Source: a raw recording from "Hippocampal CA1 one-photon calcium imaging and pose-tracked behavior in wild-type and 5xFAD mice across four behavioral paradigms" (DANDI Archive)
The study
A collection of 201 miniscope sessions from 47 mice in three open-field paradigms and a contextual fear task, made for asking how CA1 cells represent place, movement, objects and context across days, genotypes and treatments.

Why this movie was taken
It is one recording of many, not chosen for what it shows. Wild-type female F26 (C57BL/6J, 11 months), freely moving, is in the fear-conditioning chamber for the first time, a week before any shock or injection in this task; its MK-801 group label refers to later treatment. Dorsal CA1 is imaged through a GRIN lens; virally expressed GCaMP6s brightens as calcium rises in active neurons. Left: fluorescence, fixed contrast. Right: local dF/F above each pixel's 30th percentile, diffuse background removed, black 0 to white +28.8%; field-wide changes show only on the left. The 59.43 s clip starts 209 s into the session; 178 frames, about 0.34 s apart, each averaging 10 raw frames, so faster changes are blurred. Rigid motion correction; no bleaching correction. Pixels 2.5 µm. No stimulus. Scored freezing: 21.1-25.7, 31.7-32.8, 42.4-43.4, 47.5-49.3, 51.9-56.2 s.

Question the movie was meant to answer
Which places in the field change in brightness, when, and is there any relation to the mouse's movement or freezing?

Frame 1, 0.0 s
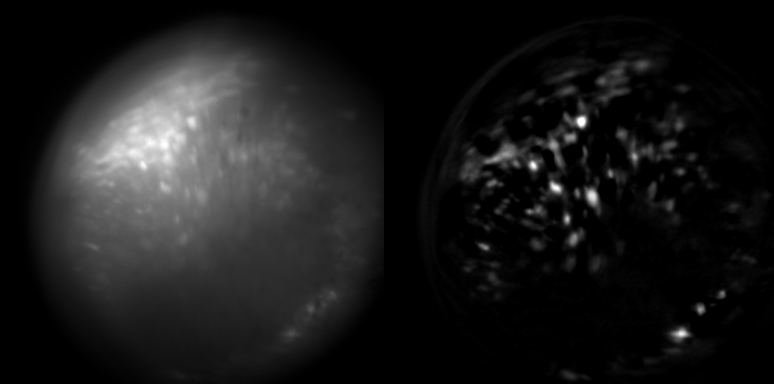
Dorsal CA1 of an awake mouse lies beneath the GRIN lens. GCaMP6s is expressed from an AAV with the broadly active CAG promoter, so most labelled cells are probably pyramidal neurons, but interneurons and some astrocytes may be labelled too (CAG-driven AAV labels presumptive astrocytes as well as neurons in mouse brain, PMC8426581). In CA1 generally, pyramidal neurons integrate CA3 and entorhinal input under the control of local interneurons, and fire sparsely, often in bursts tied to place, movement or context. Spikes admit calcium through voltage-gated channels; GCaMP6s binds it and brightens, then fades over about a second or more, so each signal is a slow trace of recent firing. This mouse is exploring a new chamber before any shock, so the recording probes how ensembles behave during movement and spontaneous pauses, not learned fear.

At this moment the network is sparsely active and the mouse is not scored as freezing. A few compact, soma-sized spots about 20–30 µm across stand well above their own baselines, scattered among dimmer neighbours, and a small separate group is active near the opposite rim. The strongest raw fluorescence comes from a dense, streaky band that shows only modest dF/F, so its brightness probably reflects heavy expression and overlapping out-of-focus cells and processes more than firing. Elongated signals may be dendrites, axons or obliquely viewed somata. One frame cannot show which cells are rising or decaying.

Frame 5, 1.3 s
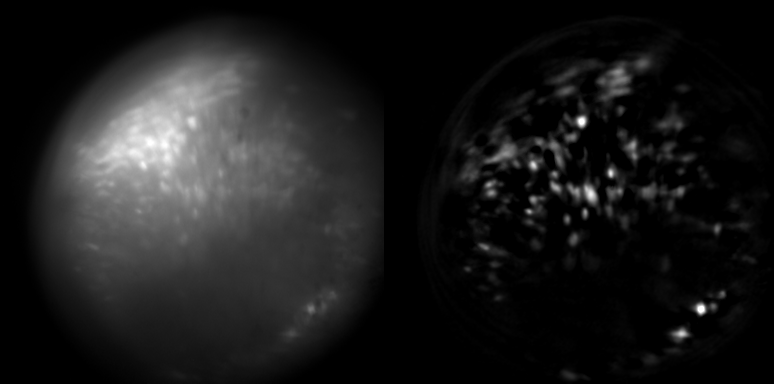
Different CA1 neurons are moving through different phases of their calcium signals, so activity is passing between cells rather than rising uniformly. In the small group near the far rim, one soma brightens steadily over the interval while its neighbour dims slightly. In the main field, a small cell appears at 0.3–0.7 s and another strengthens through 1.3 s, while a previously bright soma between them fades. Gradual rises probably reflect continued spiking integrated by GCaMP6s, and fading reflects calcium clearance and slow dye unbinding after firing slows. The brightest round soma barely changes, which fits repeated firing or slow decay.

Between 1.0 and 1.3 s, a row of cells across mid-field brightens together. This could be a synchronous burst, but its straight alignment also suits brief tissue movement left by rigid correction; whether it decays like GCaMP6s should help decide. The mouse is not freezing throughout, so no freezing relationship can be tested yet.

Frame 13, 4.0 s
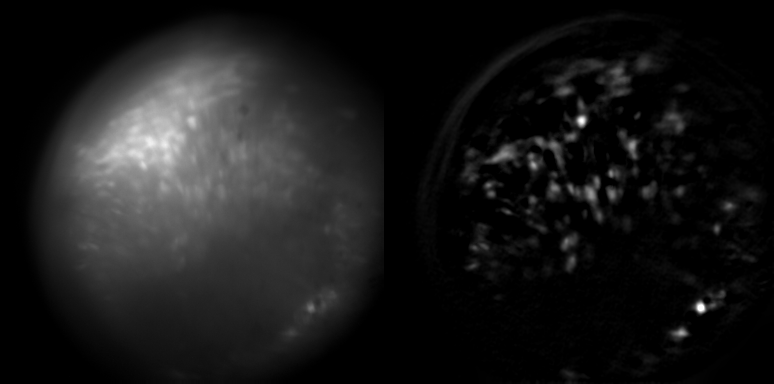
The mid-field ensemble is winding down while a few other neurons take over, so CA1 activity keeps turning over rather than shutting off together. The row that brightened at 1.0–1.3 s holds until about 1.7 s, then fades over roughly two seconds, with some members outlasting others. That gradual, uneven decay favours calcium clearance and slow GCaMP6s unbinding after firing over a momentary tissue jolt, though a slower focus shift could contribute.

As the row dims, two neighbouring soma-sized signals nearer the dark part of the field rise between 2.4 and 3.0 s, then weaken slightly. In the rim group, the brightest soma stays high while its neighbour declines, suggesting separate spiking histories. The persistently bright round soma still shows no clear transient.

By 3.7–4.0 s, faint spots emerge toward the nearby lateral edge, but an arc along the lens rim strengthens too, so small tissue displacement may explain part of this late change. The mouse is still not scored as freezing.

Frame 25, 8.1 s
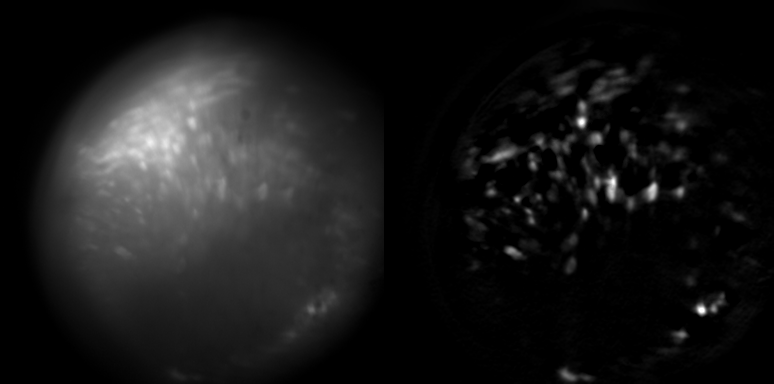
CA1 activity is passing through neighbouring cells in sequence, with each staying active for seconds. Along the mid-field row, one soma and a more lateral one brighten by 4.7 s. The lateral cell peaks around 5.4–6.0 s and fades, while a soma between them climbs from 6.7 s and is among the brightest by 8.1 s. The first soma remains bright, and its signal extends into an adjoining spot, perhaps a second cell. Below the dense band, an elongated cell rises to about 6.0 s, then slowly declines.

Such staggered, sustained signals probably reflect repeated bursts in separate neurons, as place-tuned cells can produce, but position is not shown here. The row's later members also brighten in raw fluorescence, supporting real calcium entry; the dark gap beside them may come from background subtraction rather than inhibition. The lens-rim arc from 4.0 s soon weakens while these transients continue, so displacement alone does not explain them. The mouse is still not freezing.

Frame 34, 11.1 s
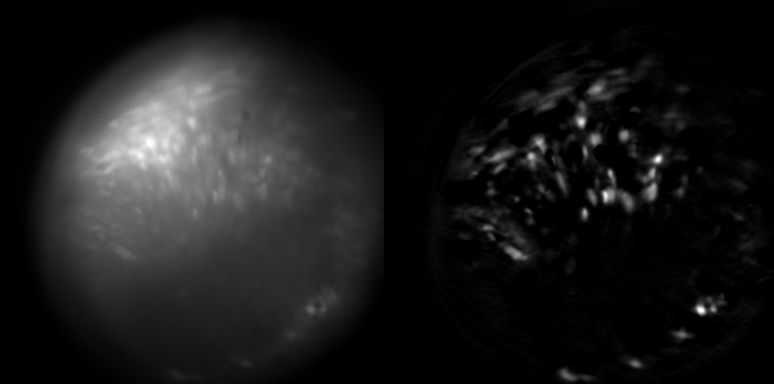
The CA1 ensemble is turning over again, as new neurons become active while some earlier ones decay. Beside the mid-field row's first soma, the adjoining spot outlasts it as the upper signal weakens after 8.7 s, supporting a second cell. The row's lateral soma fades only gradually, consistent with calcium clearance, slow GCaMP6s unbinding and perhaps some continued firing. Deeper into the lateral group, a compact soma is barely visible at 10.1 s but stands out by 10.7 s in both raw fluorescence and dF/F, so it probably fired a fresh burst. A separate cell near the rim builds from about 9.4 s, while the elongated cells below mid-field decline.

By 10.7–11.1 s, streaks below the dense band and several spots within it brighten together. This may be shared input recruiting neighbours, but the broad, abrupt change also suits a small tissue or focus shift. The mouse is still not scored as freezing, so this turnover occurs without a change in scored state.

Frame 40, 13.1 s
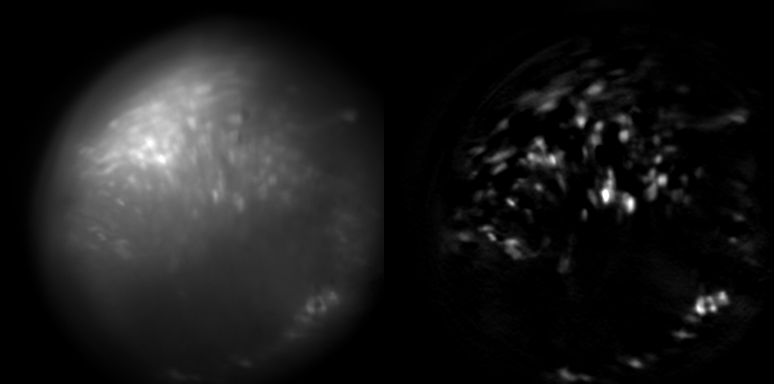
Two neighbouring CA1 neurons in the mid-field row fire strongly, probably in overlapping bursts. The spot adjoining the row's first soma and its lateral neighbour rise sharply from 11.1 to 11.8 s, stay high, then ease slightly by 13.1 s. A process-like signal above the first of these follows by 12.1–12.4 s, perhaps its dendrite or another cell. The rim group recruits further members over the same period. Meanwhile, the lateral soma that brightened at 10.7 s decays, a different cell just below it emerges at 12.8–13.1 s, and a compact cell within the dense band begins to rise at the same time.

Near the lateral edge, a soma-like spot with a long, thin process lights up from 12.4 s in both raw fluorescence and dF/F, suggesting calcium entry along one neuron, although its type is unknown.

The diffuse streaks below the dense band keep strengthening to about 11.8 s and weaken only slightly by 13.1 s, in raw fluorescence too. That slow course suits calcium in several cells and processes better than a momentary focus shift, although the faint lens-rim arc suggests that the tissue also settled into a slightly different position near 11 s, which could have sharpened some onsets. The mouse is still not freezing.

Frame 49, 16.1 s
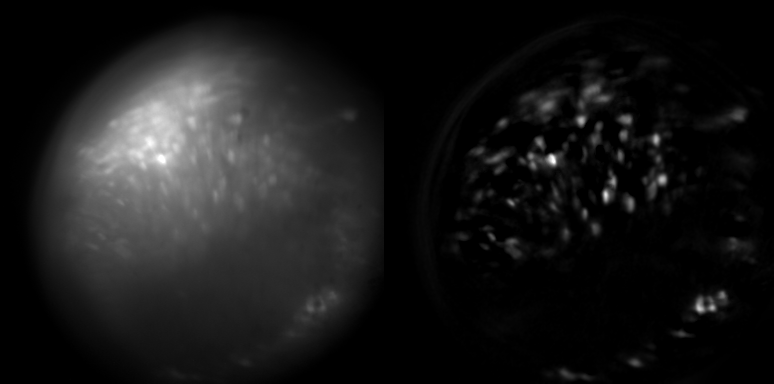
The paired mid-field neurons are recovering from their bursts while other CA1 cells become active, so turnover continues at the level of single cells. The lateral partner fades from about 13.4 s and the first more slowly, consistent with calcium clearance and differing amounts of residual firing. The signal above the first becomes a distinct, soma-sized spot by 14.1 s and stays strong as the cell below weakens, which favours a separate neuron over the dendrite suggested earlier. A small cell toward the dark region peaks around 14.8 s, a more lateral soma rises from 14.1 to 15.1 s, and one compact cell in the dense band strengthens and stays bright, probably through renewed firing.

By 16.1 s, streaks below the dense band and two spots bordering the dark region appear together as the lens-rim arc strengthens. This again suits a tissue or focus shift, although some of these cells may also be firing. The rim group remains active but slightly dimmer. The mouse is still not scored as freezing.

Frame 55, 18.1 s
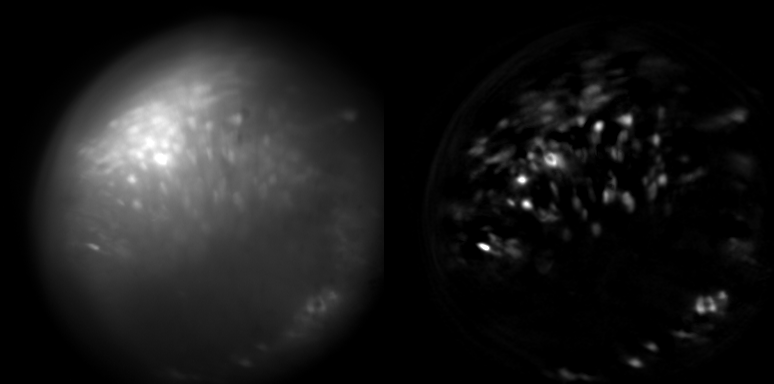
A new set of CA1 neurons is bursting one after another beneath and within the dense band while the mid-field cells wind down. An elongated cell well below the band climbs from 16.5 s and stays bright from about 17.1 s. A compact soma nearer the band follows from 17.1 s, and its neighbour rises steeply from 17.5 to 18.1 s. Another cell in the upper mid-field brightens from 17.5 s. The new cells below the band also stand out in raw fluorescence and keep rising as the lens-rim arc waxes and wanes, so calcium entry explains them better than displacement. The elongated cell was among the faint streaks at 16.1 s, so at least that one was probably starting to fire.

The compact cell within the dense band, bright since about 13 s, now takes on a ring shape with a widening halo, probably from scattered light and nearby processes. Its raw signal has reached the top of the display range, so saturation flattening its centre is at least as likely as GCaMP excluded from the nucleus. By contrast, the round soma that was brightest at the start has faded to about half its initial contrast, as expected if its firing has slowed. The mid-field pair continues its slow decay. The mouse is still not scored as freezing, so this recruitment precedes the first scored bout by several seconds.

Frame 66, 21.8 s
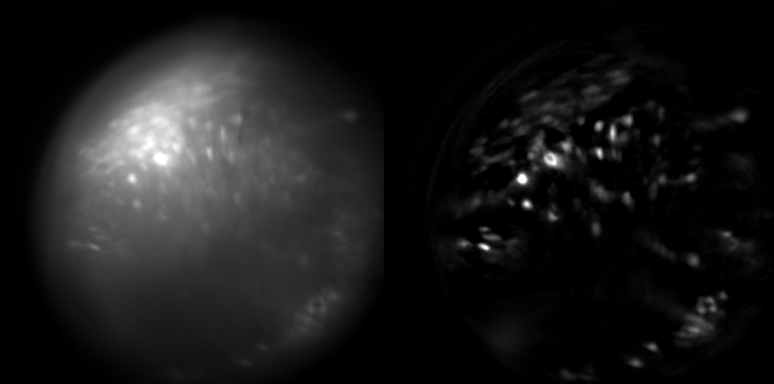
The mouse enters its first scored freezing bout at 21.1 s, and the active CA1 ensemble carries across that boundary without a general rise or shutdown. Most recruitment comes earlier. A soma beside the ring-shaped cell in the dense band rises by 19.5 s and then fades. An elongated upper mid-field cell switches on between 18.8 and 19.5 s, and another below it strengthens by 20.1 s. Both also brighten in raw fluorescence and are still bright at 21.8 s, suggesting continued firing as well as slow GCaMP6s decay. The compact soma near the dense band strengthens again by 20.1 s, while the elongated cell farther below weakens as a neighbour emerges.

A small mid-field spot rises between 20.8 and 21.2 s, straddling freezing onset. By 21.8 s, a compact soma bordering the dark region has begun to brighten with a smeared tail toward mid-field. Its raw fluorescence rises as well while the lens-rim arc stays weak, so new firing with calcium in a process is likely. The diffuse signals beside the rim group, whose main somata dim, are less certain; their smeared shapes also suit a tissue or focus shift as posture changes. One onset cannot establish a freezing response.

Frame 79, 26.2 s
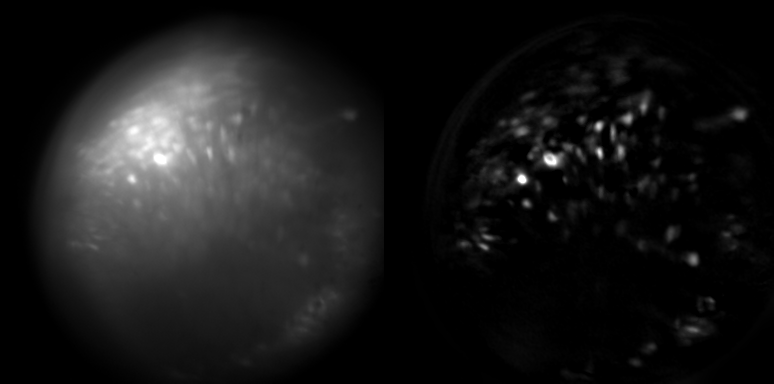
CA1 keeps recruiting individual neurons while the mouse freezes, so this pause is not a silent state for the network. As the elongated upper mid-field cell and several spots below it fade over seconds, a soma bordering the dark region fires twice, at 22.5–22.8 s and again at 24.8 s. Each time, a star-like set of branches beside it lights up within a frame or so and fades over about two seconds. Both signals rise in raw fluorescence while the lens-rim arc stays steady, so calcium entry explains them better than displacement. The branches could be that cell's dendrites or those of a second cell firing with it.

A soma at the lateral end of the upper row appears by 24.2 s, just as its more medial neighbour strengthens. The separate onsets suit successive bursts better than one shared freezing signal. The compact soma below the dense band stays bright, probably through continued firing, and the tailed soma that began to brighten at 21.8 s grows until about 22.5 s and stays active.

Freezing ends at 25.7 s. One mid-field soma brightens again by 26.2 s, but its neighbour had risen by 25.5 s, before movement resumed. Fine mid-field streaks and the strengthened lens-rim arc suggest slight tissue displacement too, so no coordinated response is clear in the first half second.

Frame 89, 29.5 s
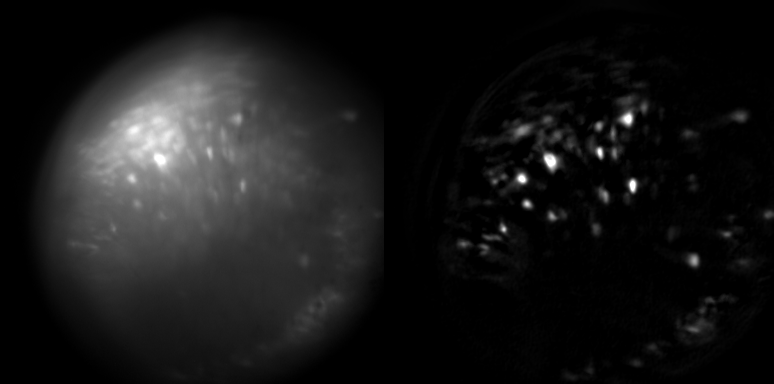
Several CA1 neurons fire within about 1.5 s of the freezing bout ending, then recover at different rates. In lower mid-field, one soma goes from barely visible at 26.2 s to one of the brightest by 27.2 s and stays bright to 29.5 s, while its medial neighbour rises alongside it but fades from about 28 s. The lateral soma of the upper row climbs over the same second, and a small pair below the ring-shaped cell brightens, then declines. The main soma also stands out in raw fluorescence, and these signals persist as the lens-rim arc weakens, so calcium entry explains them better than displacement.

A cluster of onsets therefore follows the offset as body motion picks up, perhaps because renewed movement engages place- or speed-tuned cells. One offset cannot separate that from ordinary turnover, which continues: a compact cell below the dense band strengthens again and another near the elongated cells appears by 28.5 s, while the soma bordering the dark region fades.

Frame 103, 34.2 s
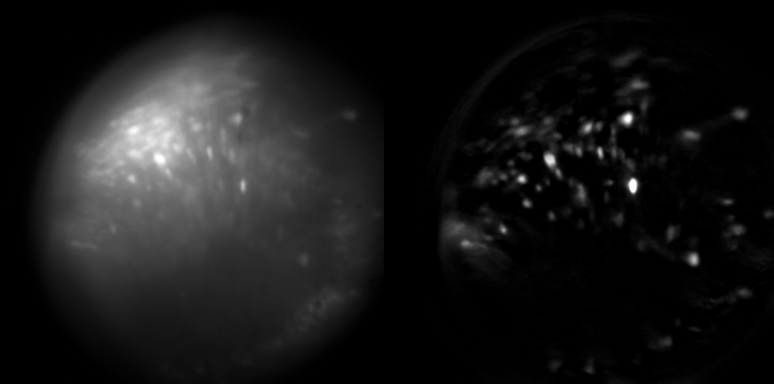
During the second scored freezing bout, 31.7–32.8 s, CA1 again shows changes in individual cells rather than a shared rise or shutdown. The lower mid-field soma stays at the top of the dF/F range, but its raw fluorescence resolves separate bursts: it rises at 30.2–30.9 s, decays throughout the freeze, and rises again from about 33.2 s, within half a second of the bout's end. Its firing therefore seems to slow during this pause, as movement- or place-related drive would predict, although the 30.2 s burst follows no bout. Along the upper row, one neuron has brightened by 31.2 s, before freezing, and an adjoining spot follows by 31.9 s before both weaken.

At freezing onset, about 31.6 s, the star-like branches and the neighbouring soma bordering the dark region light up together for a third time, then fade over about two seconds or longer. The repeated pairing makes it more likely that they belong to one cell or to two strongly coupled ones; the cell type is unknown. The ring-shaped cell dims, exposing a tail that could be a dendrite or neighbour.

Near the lens edge below the dense band, a diffuse haze begins by 32.2 s, before the lens-rim arc strengthens at 33.2 s, so it is not simply refocusing. The rim group's later loss of definition does fit a tissue or focus shift.

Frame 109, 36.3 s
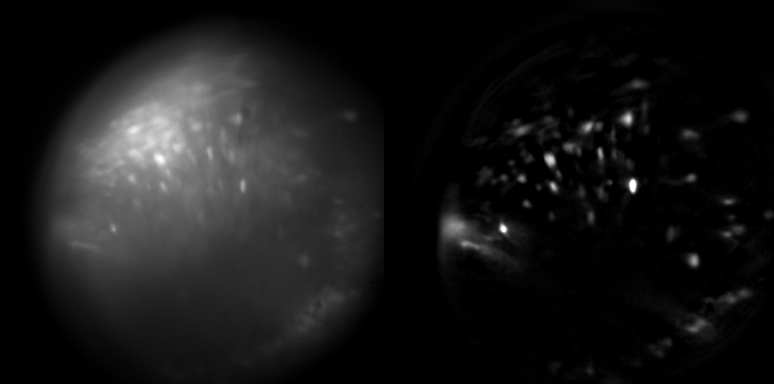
With the mouse out of scored freezing, two CA1 neurons fire strongly within about a second of each other while the rest of the ensemble mostly holds or decays. Beside the haze near the lens edge, the compact cell that first fired at 28.5 s gives a second, larger burst, climbing steeply from 34.2 to 34.9 s and staying bright. Raw fluorescence rises at the same point. A soma just below the ring-shaped cell is barely visible at 34.2 s, stands out by 35.3 s and persists, while a diffuse elongated signal nearby fades. The lower mid-field soma remains very bright but slowly decays in raw fluorescence, consistent with calcium clearance after its 33.9 s peak.

The haze itself keeps growing while the lens-rim arc weakens, so a focus shift does not explain it. It probably reflects slowly building calcium in out-of-focus cells or neuropil. Slow, confined calcium microwaves have been reported in CA1 after synapsin-promoter AAV expression of GCaMP (PMC11265795), but one diffuse patch cannot identify such an artefact here.

On the far side of mid-field, a small spot with a thin process appears by 35.6 s, probably calcium in another neuron. Along the far rim, ring-like outlines brighten together at 35.6 s. They could be cells with GCaMP-free nuclei, but the tissue there shifts too, so a focus change is at least as likely as coordinated firing.

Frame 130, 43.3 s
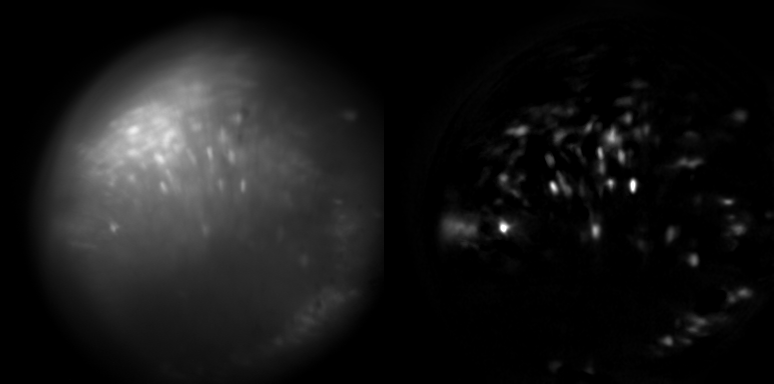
CA1 enters its third scored freezing bout (42.4–43.4 s) with brisk recruitment of single cells but no field-wide rise. Between 42.3 and 43.3 s, a cell below mid-field brightens sharply in both raw fluorescence and dF/F, with a thin process leading back toward the cell band, perhaps its dendrite. The star-like branches and their partner soma bordering the dark region also rise together for a fourth time, at about 42.6 s, while the lens-rim arc stays steady, again during freezing. An upper mid-field cluster strengthens too, but had begun by 42.3 s, so freezing alone does not explain it.

The lower mid-field soma bursts again at 37.9–38.6 s, then decays steadily up to and through the bout. On its medial side, a soma just above the neighbour that fired after the first bout brightens by 38.6 s, fades, then partly recovers by 43.3 s. The ring-shaped cell continues a decline that began near 31 s, in raw fluorescence too, suggesting its firing has slowed. The soma below it strengthens by 39.6–41.0 s, and an elongated signal beside it follows. The compact cell near the lens edge dims by 38.6 s, fires again at 39.3–40.0 s, and broadens slightly by 43.3 s, while the adjacent haze peaks near 37.6 s and then fades. Their different courses support separate sources.

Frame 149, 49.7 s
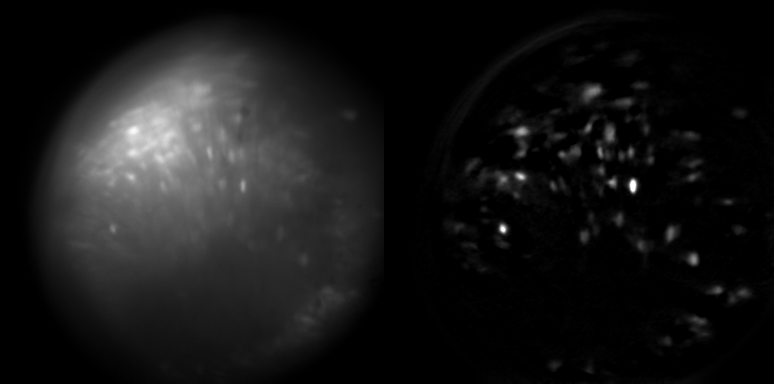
CA1 passes through its fourth scored freezing bout (47.5–49.3 s) with a mixture of decay and new bursts in different cells. The lower mid-field soma bursts at 44.0–44.7 s, within a second of the third bout's end, then declines to a plateau during this bout and rises only slightly at 49.4 s, just after it. Its medial companion peaks near 45.0 s, dims before freezing begins, and fires again at 48.3–48.7 s during it. Two upper-row cells rise at about 47.3–47.7 s, around freezing onset. The soma below the ring-shaped cell declines in both raw fluorescence and dF/F, probably as firing slows. The cell with a thin process fades by 45.3 s, and an adjacent cell outlasts it.

The compact soma just below the dense band, dim since about 41 s, fires again from 48.7 s and is brighter by 49.7 s, in raw fluorescence too. Its rise spans the bout's end, suggesting firing not confined to either state. The rim group strengthens by 47.7 s, then loses definition.

The star-like branches and partner soma beside the dark region rise once more at 49.0–49.4 s, beginning in the last moments of freezing. The lens-rim arc strengthens only at 49.7 s, so refocusing does not explain this fifth joint event. At 44.3–45.3 s the arc is also stronger, when movement probably shifts the tissue slightly.

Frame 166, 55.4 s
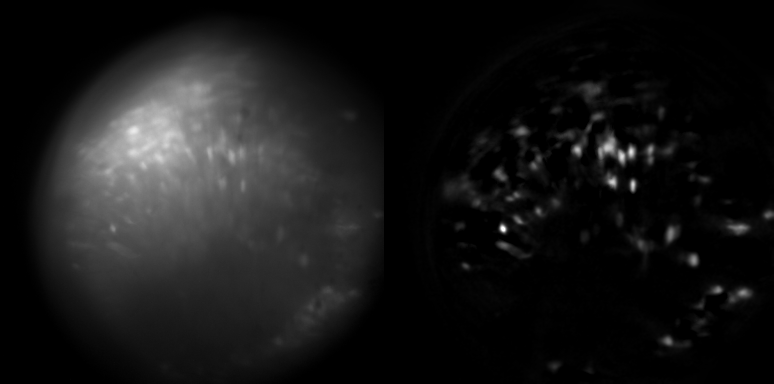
CA1 recruits several neurons during its fifth and longest-running spell of late freezing (from 51.9 s), so immobility again comes with active cells. In the upper mid-field row, two separated somata rise steeply between 52.4 and 53.4 s and stay bright. Cells between them follow by 55.4 s, in raw fluorescence too. These stepwise onsets, with the lens-rim arc faint, favour successive bursts over displacement; one of the two also fired around the fourth bout's onset. In CA1 generally, pauses can accompany sharp-wave ripple reactivation or location-specific firing; neither can be identified here.

Below mid-field, a soma that rises at 49.7–50.4 s, just after the fourth bout, decays over several seconds. The lower mid-field soma weakens throughout this freeze, while its medial companion, already active at 50.7 s, fires again by 53.7 s. The compact cell near the lens edge gives another burst at 51.7–52.0 s, and beneath it an elongated signal emerges from 52.4 s and persists, probably calcium in a process or obliquely viewed soma.

At 55.1–55.4 s, the star-like branches beside the dark region and their partner soma rise together again while the arc stays faint. This is their sixth joint event, and every one has begun within a scored bout or within a frame of its onset. That supports a link between the two signals and hints at one with immobility, although five bouts are few.

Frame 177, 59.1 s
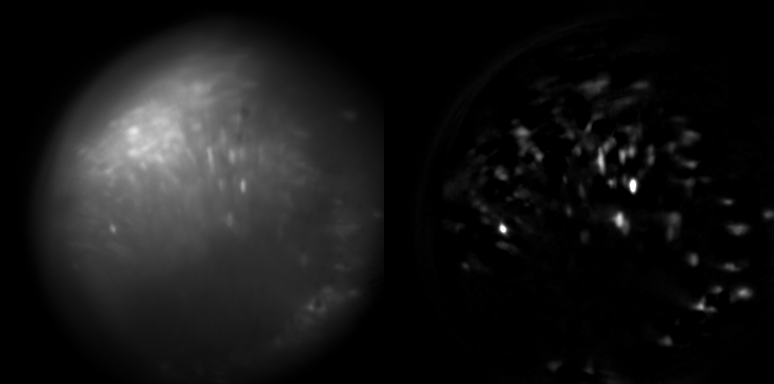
CA1 recruits cells on both sides of the fifth bout's end at 56.2 s, while the upper-row ensemble active during freezing decays. An elongated neuron sharpens by 56.1 s, just before freezing ends, and stays bright. The lower mid-field soma's medial companion also peaks then, but fades over about three seconds. The lower mid-field soma itself, which decayed through the bout, rises again at 56.7–57.8 s and remains very bright, while the cell below it that fired at 50 s brightens again from 56.7 s and persists. The compact cell near the lens edge begins another burst at 58.8–59.1 s.

The lower soma and the cell below it also brighten in raw fluorescence and hold as the lens-rim arc strengthens and weakens, favouring spiking over displacement. The soma has now risen within about a second of all five bout ends, though only weakly after the fourth, and has otherwise decayed or held level during freezing. Drive by renewed movement, or by a place the mouse enters when it moves, would fit, but its bursts at 30.2 and 37.9 s followed no bout.

The star-like branches fade over about two seconds from 55.4 s, as after their earlier events, so calcium clearance accounts for their loss. Across the clip, cells turn over in both states, with no field-wide freezing response.

